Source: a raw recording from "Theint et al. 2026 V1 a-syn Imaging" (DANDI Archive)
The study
Thy1-jRGECO1a mice received injections into primary visual cortex (V1) of either alpha-synuclein pre-formed fibrils, which seed aggregates like those of Lewy body dementias, or a control solution. They were imaged awake through a cranial window over the following months, to learn how cortical alpha-synuclein pathology affects spontaneous and visually evoked neuronal activity.

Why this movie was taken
It is one of many recordings from several mice, made here 4 months after injection with the head-fixed mouse in front of a black screen; no stimulus is given. The file does not say which injection this mouse got. A single plane in upper-layer V1 is shown. Left: fluorescence of the red calcium indicator jRGECO1a, which brightens in neurons and their processes when they fire; it does not report aggregates. Right: rise above baseline (each pixel's 30th percentile in the clip), black 0% to white +71%, same field; faint flickering grain is photon noise. Pixels 1.1 µm; 150 frames, 0.4 s apart, each averaging four raw frames, from 0 to 59.6 s, an excerpt of a longer session. Sideways motion was aligned (shifts up to 9 raw pixels); motion in depth remains. The clip was not chosen for its content and may be uneventful.

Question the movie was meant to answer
Which neurons or processes in this field are spontaneously active without visual stimulation, when, and how often?

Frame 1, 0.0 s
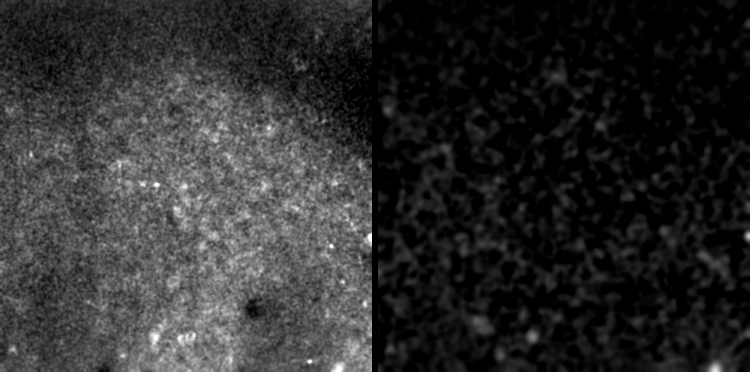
This is upper-layer visual cortex in an awake mouse, where pyramidal neurons (the cells Thy1 lines mainly label) are embedded in a felt of dendrites, spines and axons. When a neuron spikes, voltage-gated channels admit calcium, which binds jRGECO1a and brightens it within a fraction of a second. The signal fades quickly as calcium is pumped out: in visual cortex of anaesthetised Thy1-jRGECO1a mice its half-decay was about 0.11-0.18 s [PMC6181368], so a short burst may fill only one or two of these 0.4 s frames. Synaptic input can also raise calcium in single dendrites or spines. With only a black screen, any activity should come from ongoing cortical and thalamic drive and from arousal or movement. The study asks whether alpha-synuclein pathology alters that activity, but this mouse's injection is unknown.

At this moment most of the plane is near baseline. Diffuse indicator fluorescence fills the neuropil, with few clear cell bodies and scattered bright puncta that could be cross-cut processes or static deposits; brightness alone does not mean firing. The round dark gap low in the tissue is probably a vessel, and the dim upper margin may lie beneath a surface vessel. Only a few small spots, along the lower and right margins, exceed baseline, along with a faint short streak that may be a dendrite. They may be active, but edge spots could also reflect motion, so their recurrence must decide.

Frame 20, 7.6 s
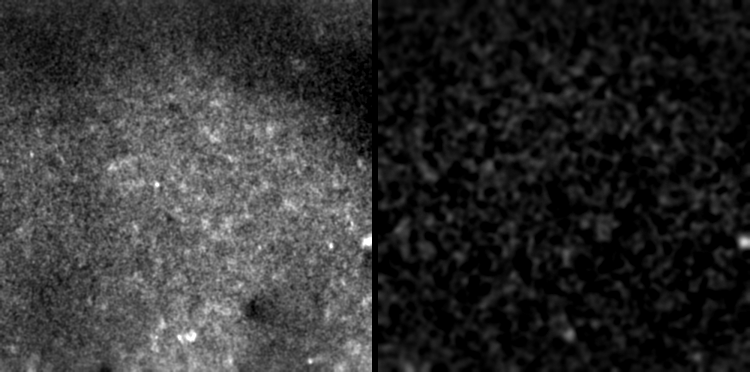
The network stays mostly quiet, and its few signals are brief and local rather than shared by many cells. The spots along the lower margin and the faint streak seen at the start are back near baseline within a frame or two. That fits short calcium transients, but their onset was missed, so a small movement remains possible.

The clearest signal comes from a structure cut by the right margin. It brightens at 2.8 s, peaks at 3.2 s, is back near baseline by 3.6 s and rises again at 7.2 and 7.6 s. A repeat at the same place suits a cell or process firing twice, although at the very edge a small shift could expose a bright object. It lies near, but not exactly at, the marginal spot of 0 s.

A structure above and to the right of the presumed vessel, about 45 µm from it, is weakly raised from 4.8 to 5.6 s and gone by 6.4 s. It lies well inside the field and its neighbours do not change, so weak calcium entry is likely there, in a small soma or thick dendrite. Several puncta, including the central one, stay bright with little rise above baseline, so their brightness is not evidence of firing.

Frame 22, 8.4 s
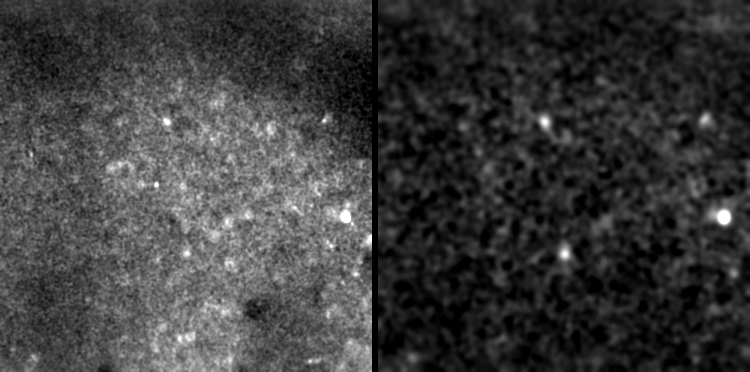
A group of neurons becomes active together here for the first time. Four compact sites, scattered across the middle and right side of the field, are raised at 8.0 s and clearly so at 8.4 s, while the diffuse neuropil signal climbs by about 5% and then 9%. The strongest site, just inside the right margin, becomes a round body about 12 µm across, the size of a cell body; the others measure about 8-9 µm, which would suit small somata, parts of somata or thick dendrites.

A rise shared by separate cells and by the axons and dendrites between them suits common drive, such as arousal or the onset of movement, which raises activity in mouse visual cortex in other work. Nothing here records the animal's state, so that cause is a guess. Tissue moving in depth is the alternative, but the static fine pattern of the neuropil keeps its usual sharpness and match, and the lower pair only returns to its ordinary level after a small rise of its own. Entry into focus is therefore unlikely to explain most of it.

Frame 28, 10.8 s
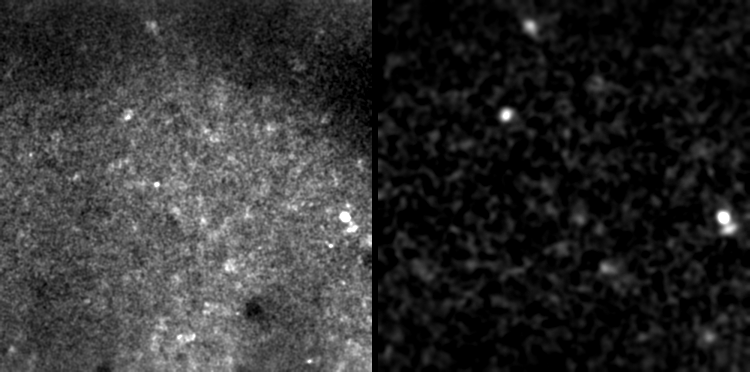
The population stays active for more than two seconds, with each site following its own course. The neuropil is 9-11% above baseline from 8.4 to 9.6 s, still about 5% up at 10.0 and 10.4 s, and near baseline by 10.8 s. Around ten sites are raised at once near 9.2 s, against usually none to two before this. The lower mid-field site halves by 8.8 s but stays weakly raised, the upper-middle one fades over about a second, and the one near the dark upper right lingers. This is best read as a spell of shared drive in which individual neurons fire at different moments.

The marginal body stays intense to 9.6 s, falls by more than half at 10.0 s and is strong again at 10.4 and 10.8 s. jRGECO1a can decay that far within one frame in these mice, and other sites appear at 10.0 s while it dims, so a pause between two bouts of spiking is plausible. The static texture matches slightly less well at 9.6-10.0 s, so a small movement may contribute.

At 10.4 s a separate structure about 14 µm below the marginal body lights up and strengthens by 10.8 s, probably a neighbouring cell or dendrite. A compact upper-left structure flares at 10.8 s, near a site raised at 8.8-9.2 s.

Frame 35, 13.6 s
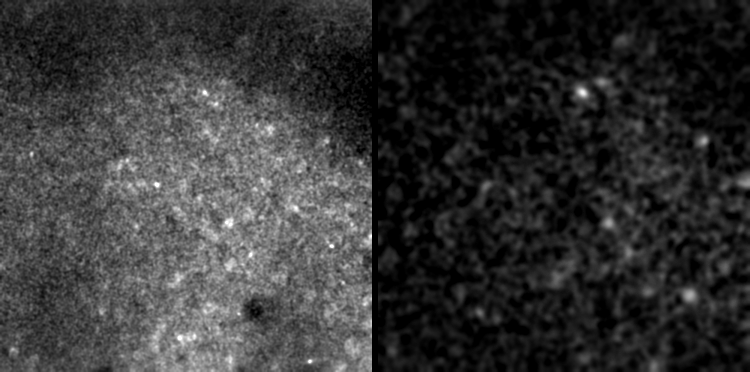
The population spell winds down between 11.2 and 12.0 s. The marginal body is intense to 11.2 s and weak at 11.6 s, while the structure below it stays raised to 11.6 s, so they are probably separate. The upper-left structure holds for three frames, a mid-field one peaks at 11.6 s, and an upper-middle one is bright in that frame alone. At 12.0 s most of these are near baseline. A fall this fast is within what jRGECO1a allows in these mice, and the static texture does not change, so firing that stops at several sites is a better reading than tissue leaving focus. The shared ending suggests that a common drive was withdrawn.

The mid-field structure is the most persistent. It builds from 11.2 to 11.6 s, is low at 12.0 s, is back at 12.4 s, peaks again at 12.8 s and then weakens slowly to 13.6 s, which suits two bursts in the same cell or thick dendrite. A second site about 50 µm below it is active from 11.6 to 12.8 s. Another upper-middle spot, weak at 13.2 s and strong at 13.6 s, and one above and to the right of the vessel begin new, isolated signals as the neuropil lifts again by about 7%.

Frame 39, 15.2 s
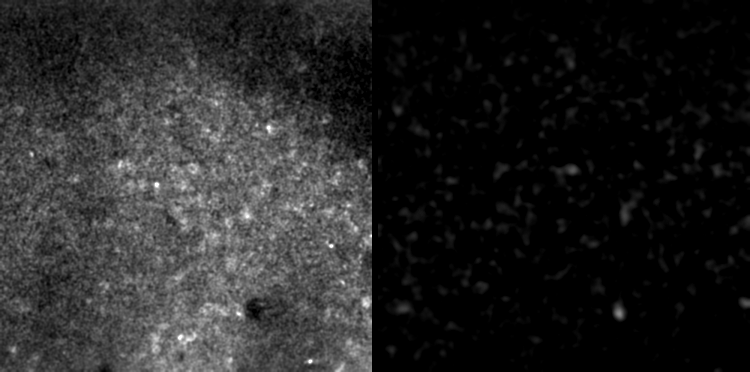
Two separate neurons or thick dendrites give the clearest signals here, one right of the mid-field site and one beside the dark upper-right region. Both are faint at 14.0 s, strong at 14.4 s and weak by 14.8 s, a rise and partial fade that suit brief bursts. The upper-right site was also raised at 8.4-9.2 s, so it is active a second time. Their matched timing suggests shared input, since the static texture stays sharp through all three frames, but one coincidence cannot prove it. The upper-middle spot of 13.6 s is gone by 14.0 s, a brief course that is still compatible with a short burst.

At 15.2 s the diffuse neuropil signal falls to about 4% below baseline, from about 4% above it. The static puncta and the fine tissue pattern are as bright and sharp as ever, so the tissue has not visibly left focus. A brief pause in the ongoing activity of many axons and dendrites is the simpler reading. A structure at the edge of the presumed vessel is bright at 14.8 s and weaker at 15.2 s. It lies more than 50 µm from the one that brightened at 5.2 s, so it is a different site, and its place at the vessel edge leaves a small shift possible.

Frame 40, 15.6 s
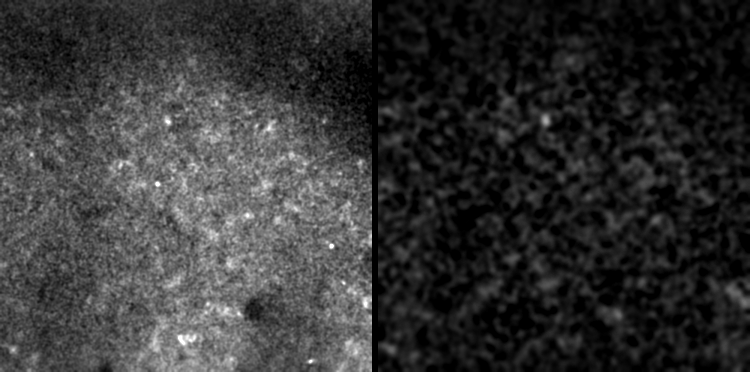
The diffuse neuropil signal swings from about 4% below baseline at 15.2 s to about 6% above it at 15.6 s, almost everywhere in the plane. Many axons and dendrites becoming active together, for instance with arousal, would do this. The static puncta and fine texture hold steady through the swing, so neither a change of focus nor a change in excitation explains it well. The dim upper margin rises too, as expected if neuropil lies beneath a surface vessel that only shades it. The larger of the lower pair brightens slightly in the same frame.

One compact upper-middle structure stands well above this general lift. It is at the site that was active from 8.4 to 9.2 s, so the same small soma or thick dendrite probably fires a second time, more weakly. The structure at the vessel edge has largely faded after two frames, a brief course that suits a small transient.

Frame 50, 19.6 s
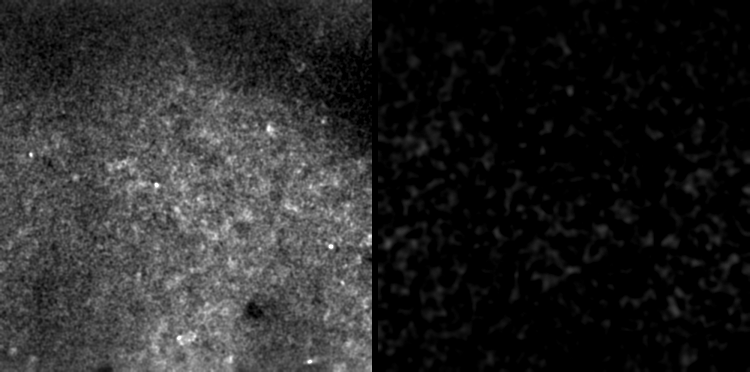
A compact structure above and to the right of the presumed vessel gives a strong, graded signal: it is faintly raised at 16.8 s, strong at 17.2 s, saturated at 17.6 s and back near baseline by 18.0-18.4 s. It is the site that was weakly raised near 5.2 s, so the same cell or thick dendrite is active again and more strongly. A build-up held for about a second is longer than the indicator's own decay, which suits several spikes. The tissue texture is as sharp as at any time, so movement is unlikely to be responsible.

At 18.0 s a different set of sites follows as the neuropil lifts by about 5%. Two adjacent structures at the left flare, the lower one to saturation, together with one right of mid-field and one near the right margin. Most are weak or gone by 18.4 s, which suits brief bursts under weakly shared drive. The lower-left site lasts longer, from 17.6 to 18.4 s. The structure cut by the right margin flashes at 18.8 s, at the place active near 3.2 and 7.6 s.

By 19.6 s the neuropil is about 3% below baseline and no site is active. The static pattern is unchanged, so this looks like a genuinely quiet moment.

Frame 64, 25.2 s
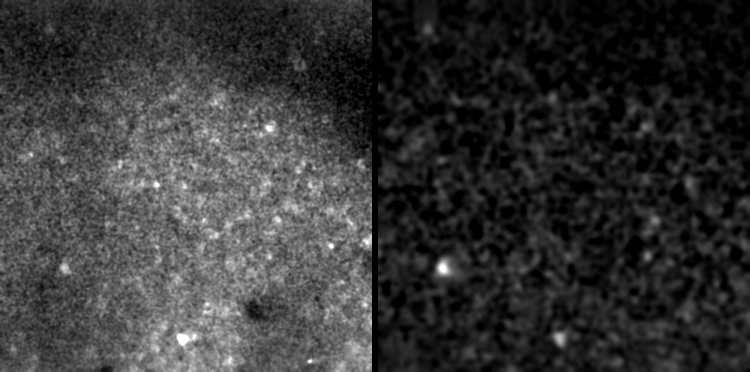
The network is in a quiet stretch, with activity moving from one site to the next and no shared burst. The bright structure near the dark upper-right region is the best candidate: it rises at 21.6 s, saturates at 22.0 s while almost everything else is silent, and fades through 22.4 and 22.8 s to baseline by 23.2 s. This graded course, some three frames from peak to baseline, suits a burst in a neuron or thick dendrite that is already bright at rest. The same site was raised at 16.0 s, so it is active again. A smaller neighbour is raised at 21.6 s only.

A compact mid-field structure is strong in the single frame at 22.4 s, as a short burst would be with this fast indicator; the spot at 24.4 s lies clearly apart from it, so this is not one site firing twice.

At 25.2 s a lower-left structure is strongly raised, with a faint surround, having been near baseline at 24.4 s. It measures about 10 µm, which suits a small soma or a thick dendrite. The neuropil lifts by about 5% and the larger of the lower pair brightens too, while the static texture stays the same, so weak shared drive is likelier than movement in depth.

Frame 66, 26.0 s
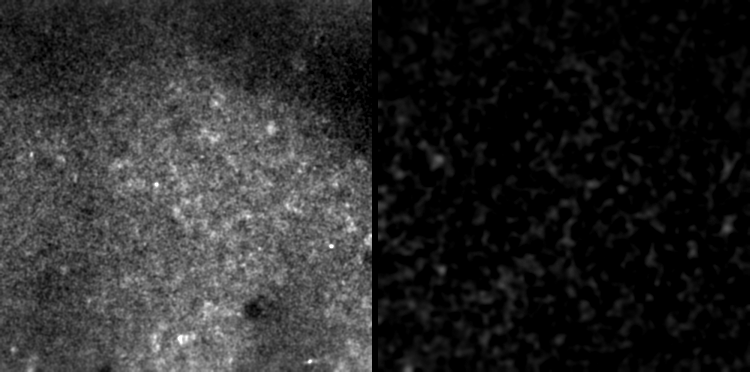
The lower-left structure now shows a graded decline, which strengthens its case as a real calcium transient. It is strongest at 25.2 s, clearly weaker at 25.6 s and only faintly raised at 26.0 s, a fall within about a second that suits calcium being cleared after a brief burst of firing or local input. Its faint surround is gone by 25.6 s, leaving a compact spot about 9-10 µm across, too wide for a single bouton and more in keeping with a small soma, part of a soma or a thick dendrite.

The larger member of the lower bright pair is offset in time, already raised at 25.2 s and peaking at 25.6 s after the general neuropil lift has subsided. By 26.0 s it has fallen close to its usual brightness, and the bright structure near the dark upper-right region, mildly raised since 24.8 s, also returns to its resting level. The static texture keeps its usual match throughout, so the falls more probably reflect calcium clearance at separate sites than tissue moving out of focus.

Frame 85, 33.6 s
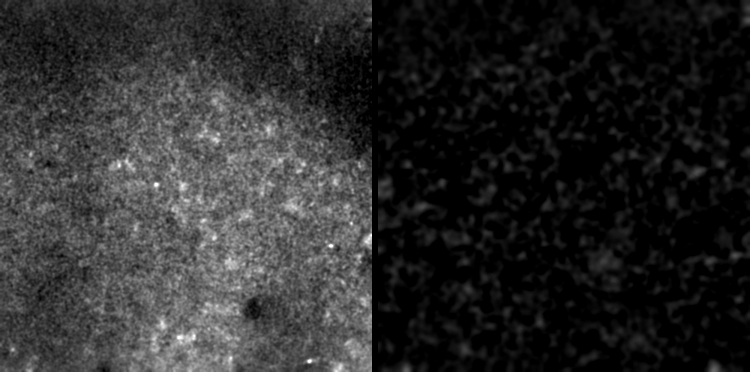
A local group in the lower tissue gives the main event here. The larger of the lower pair is weakly raised at 28.4 s and saturates at 28.8 s together with a separate structure below and to the left of it, and both fall to weak levels at 29.2 s and are gone by 29.6 s. Each measures about 9 µm, and the static texture is unchanged, so two neighbouring neurons or thick dendrites driven by shared input is the likely reading. The larger of the pair was last active at 25.6 s. At the right margin, the structure just below the marginal body, active at 10.4-11.6 s, is raised alone at 28.4 and 28.8 s.

A structure directly above the presumed vessel is weakly raised at 29.2 s, near baseline from 30.0 to 30.8 s, strong at 31.2 s and gone by 31.6 s. These look like two brief events. It lies about 20 µm to the left of the site that flared at 17.6 s, so it is a separate cell or process.

At 32.4 s the upper neighbour of the marginal body is active by itself, with a mid-field spot and then a left-margin one following at 32.8 s. By 33.6 s only a faint, broad patch remains above and to the left of the vessel, possibly a soma, though barely above the grain.

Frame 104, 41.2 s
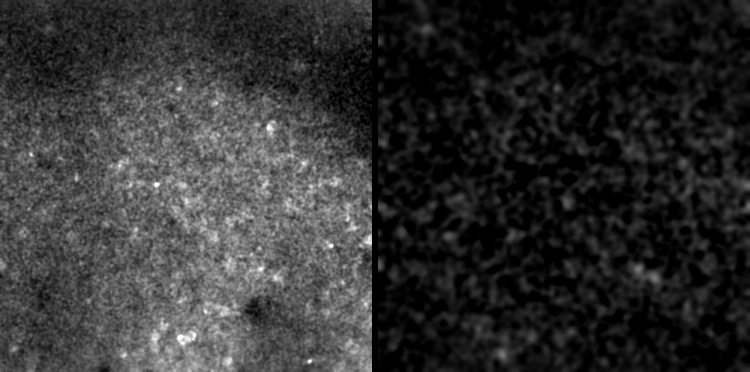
The network is at its quietest, and one neuron-sized structure to the left of and above the presumed vessel gives the clearest signal. It saturates at 37.2 s while the rest of the plane is near baseline, is half as strong at 37.6 s and is gone by 38.0-38.4 s, with a weaker rise at 39.2 s. It is the site that was strong at 22.4 s, so the same small soma or thick dendrite is probably active repeatedly. The broad patch seen at 33.6 s has faded by 34.0-34.4 s.

At 36.0 s an upper-middle structure and the structure cut by the right margin rise together with a general neuropil lift of about 5%, and at 36.4 s the upper neighbour of the marginal body and the larger of the lower pair follow. The static texture stays put, so weak shared drive is likelier than movement. Single-frame signals follow at an upper-middle site at 38.0 s and at a fainter upper site at 38.8 s.

At 40.4 s the larger of the lower pair brightens strongly as the neuropil lifts again, and at 41.2 s two adjacent sites appear above the vessel. They are the two places active earlier, at 17.6 and 31.2 s, which suggests that neighbouring cells or processes are now starting together.

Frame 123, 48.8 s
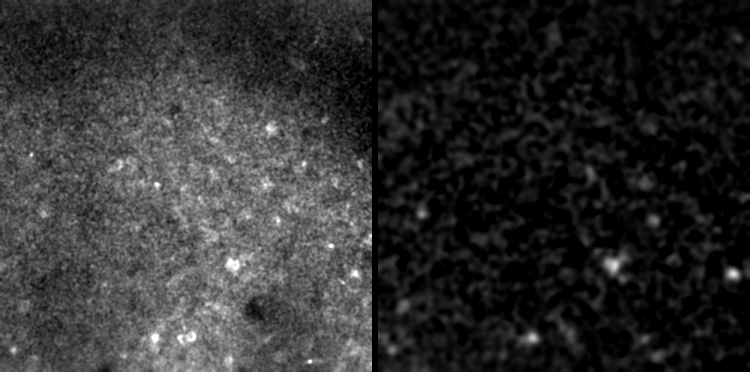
A cluster of cells in the lower tissue is active first. The two adjacent sites above the vessel grow together at 41.6 s; the left one is then gone, while the right one dips at 42.0 s, returns at 42.4 s and is gone by 42.8 s. Neighbours that rise together and part company suit shared input to two separate cells or processes. The larger of the lower pair is strong at 41.6 s, low at 42.0 s and strong again from 42.4 to 43.2 s, falling through 43.6 s, the longest signal at that site. A left-side structure peaks at 42.8 s and is faintly raised again at 47.6 and 48.8 s. At 44.0 s one structure near the upper edge of the bright tissue saturates for a single frame while the plane is otherwise silent, as expected of an isolated burst.

At 48.4 s about eight sites become active within one frame: a large structure above and to the left of the vessel, both members of the lower pair, the site right of mid-field that fired at 14.4 s, and others toward the right margin. The large structure is about 14 µm across, is visible at rest and sits where the faint patch lay at 33.6 s, so it is probably a soma. Its lobed remnant and the right-margin site are still bright at 48.8 s while the others fade. The static puncta hold steady, so this looks like a brief shared burst.

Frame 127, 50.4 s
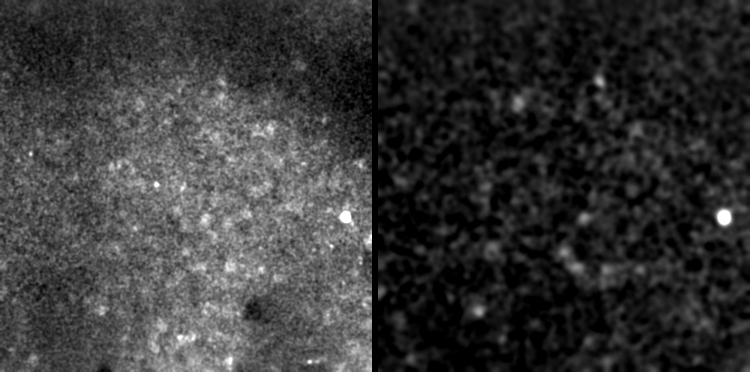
The marginal body, the same site that was active from 8.0 to 11.2 s, begins a second long signal. At 49.2 s it is the lower of two faint adjacent spots about 14 µm apart; it then climbs in every frame to saturation at 50.0 and 50.4 s while its upper neighbour fades. A build-up over more than a second at a fixed site suits repeated spiking, with calcium entering faster than it is cleared. Its round shape and width of roughly 8-12 µm suit a small soma.

The tissue does move a little here: from 49.2 to 50.0 s several static puncta lose about a third of their contrast and the fine texture matches less well than at almost any other time. Movement may therefore have shaped the onset. By 50.4 s the puncta have largely recovered and the body is still saturated, which favours calcium. The neuropil is 4-7% above baseline and six to nine sites are raised at once, so the body seems to be part of a second population spell, perhaps one that accompanied the animal's movement.

The lobed soma-like structure weakens at 49.2 s and is gone by 49.6 s, a graded loss that favours a real transient. The lower mid-field site, last clearly active at 8.4-10.4 s, stays raised from 49.2 to 50.4 s, slowly weakening.

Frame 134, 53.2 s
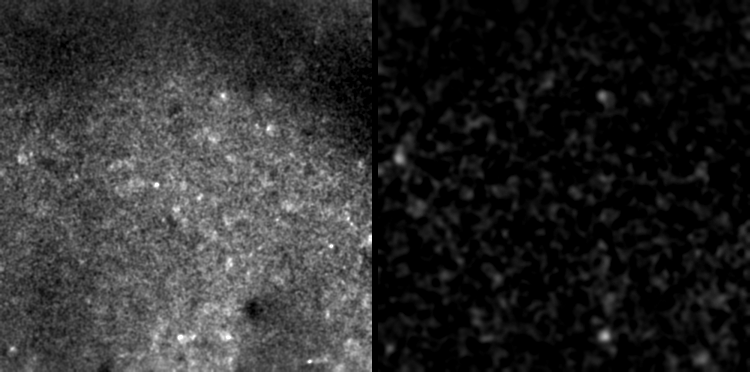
The marginal body completes its signal and is the best candidate for sustained firing. It stays saturated to 51.6 s, halves by 52.0 s, rises again at 52.4 s and is near baseline by 53.2 s. About two seconds of strong signal with a second, smaller peak suits a train of spikes followed by another short burst. The static texture matches less well at 51.2 s, while the body is still saturated, and is close to normal at 52.0 s when it falls, so calcium clearance explains the fall better than defocus.

Other sites take turns in the same spell. A mid-field structure builds from 50.4 to 51.2 s, is still strong at 51.6 s and is gone by 52.0 s, when a separate spot to its left becomes bright and lasts to 52.8 s; this is not one process firing twice. The soma-like structure above and to the left of the vessel is active again at 52.0 and 52.4 s, weaker at 52.8 s and gone at 53.2 s. Seven to nine sites are active at once until 52.4 s and one by 53.2 s, while the neuropil falls from about 8% above baseline to its resting level. The staggered courses suit cells sharing a drive rather than a single synchronous burst.

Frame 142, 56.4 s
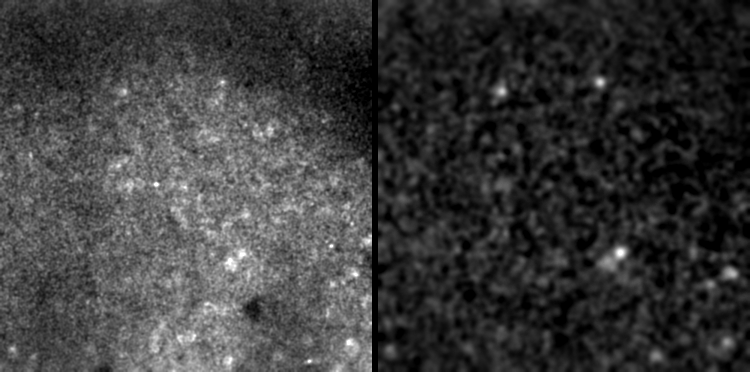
The network is nearly silent for most of this interval, then becomes active at many sites within one frame. The weak signals at 53.2 s, near the upper edge, at the left margin and beside the lower pair, have largely gone by 53.6 s. The structure cut by the right margin, a different one from the marginal body, peaks briefly at 54.8 s and a spot near the dark upper-right region at 55.2 s. One left-side structure stays faintly raised from 54.8 to 56.0 s, strongest at 55.6 s; it is the site active at 42.8 s, which makes slow or repeated calcium entry more credible.

At 56.4 s about seven sites rise together as the neuropil lifts by about 8%. Two are adjacent above the vessel: the soma-like structure active at 48.4 and 52.4 s and a stronger, smaller one beside it. Two upper sites and several at the lower right join in. Shared drive, perhaps with arousal, would recruit cells and neuropil together in this way. The fine texture matches less well in this frame and the static puncta dim slightly, so a small movement probably accompanied the burst, but it is too slight to explain rises of this size.

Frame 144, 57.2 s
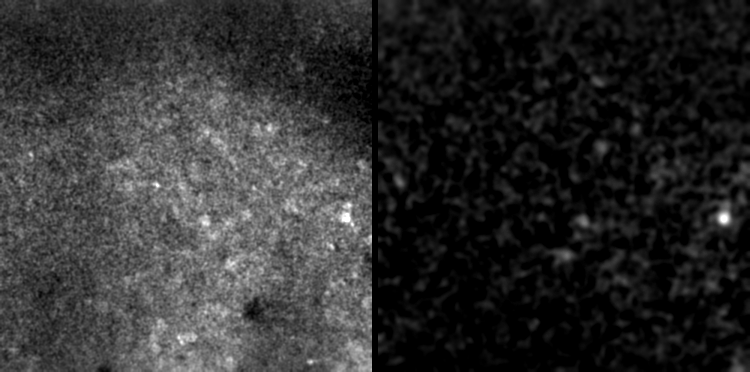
Activity passes between two neighbouring structures near the right margin: at 56.8 s the upper one flares from near baseline with the lower, the marginal body, only faint; by 57.2 s the marginal body is saturated and the upper one weak. They lie about 14 µm apart, and earlier each has been bright without the other, the upper at 32.4 s and the lower for long stretches at 8-11 and 50-52 s. That favours two cells or dendrites firing in turn over one process crossing the focal plane. Movement contributes at this moment, however: at 57.2 s the fine texture and the static puncta, the central one included, dip by about 15%, one of the largest losses of the clip. The exact size of the second flare is therefore uncertain.

The two structures above the vessel, active at 56.4 s, stay bright through 56.8 s and are near baseline at 57.2 s as the neuropil falls by about 5%. Clearance of calcium within one frame is possible with this indicator, but defocus may have hastened it. The upper sites had already faded by 56.8 s, so the burst does not end everywhere at once.

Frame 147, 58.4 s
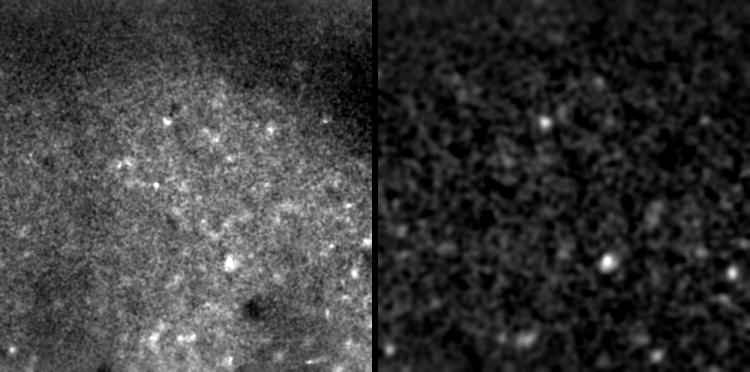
The network again shows separate, staggered signals. The soma-like structure above and to the left of the presumed vessel is barely raised at 57.6 s, then strong at 58.0 and 58.4 s, its third activation since 52.0 s. It is about 13-16 µm across and visible at rest, so repeated spiking in a neuron's cell body is the likely reading. A short tail at 58.0 s, perhaps an adjoining process, is gone by 58.4 s.

The site right of mid-field, which fired at 14.4 and 48.4 s, has a different course: strong at 57.6 and 58.0 s, then weak. It measures about 9 µm, too wide for a bouton and more like a small soma or thick dendrite. An elongated structure beside the lower pair peaks at 58.0 s and is weaker at 58.4 s, a graded fall that would suit calcium clearance.

The marginal body's signal vanished in one frame, by 57.6 s, just as the tissue texture regained its usual sharpness, so movement may have shaped that flash. At 58.4 s the upper-middle site active at 8.4 and 15.6 s, and a lower right-margin one last seen at 56.4 s, both rise as the neuropil lifts by about 6%. The texture is normal in that frame, which favours calcium entry under shared drive.

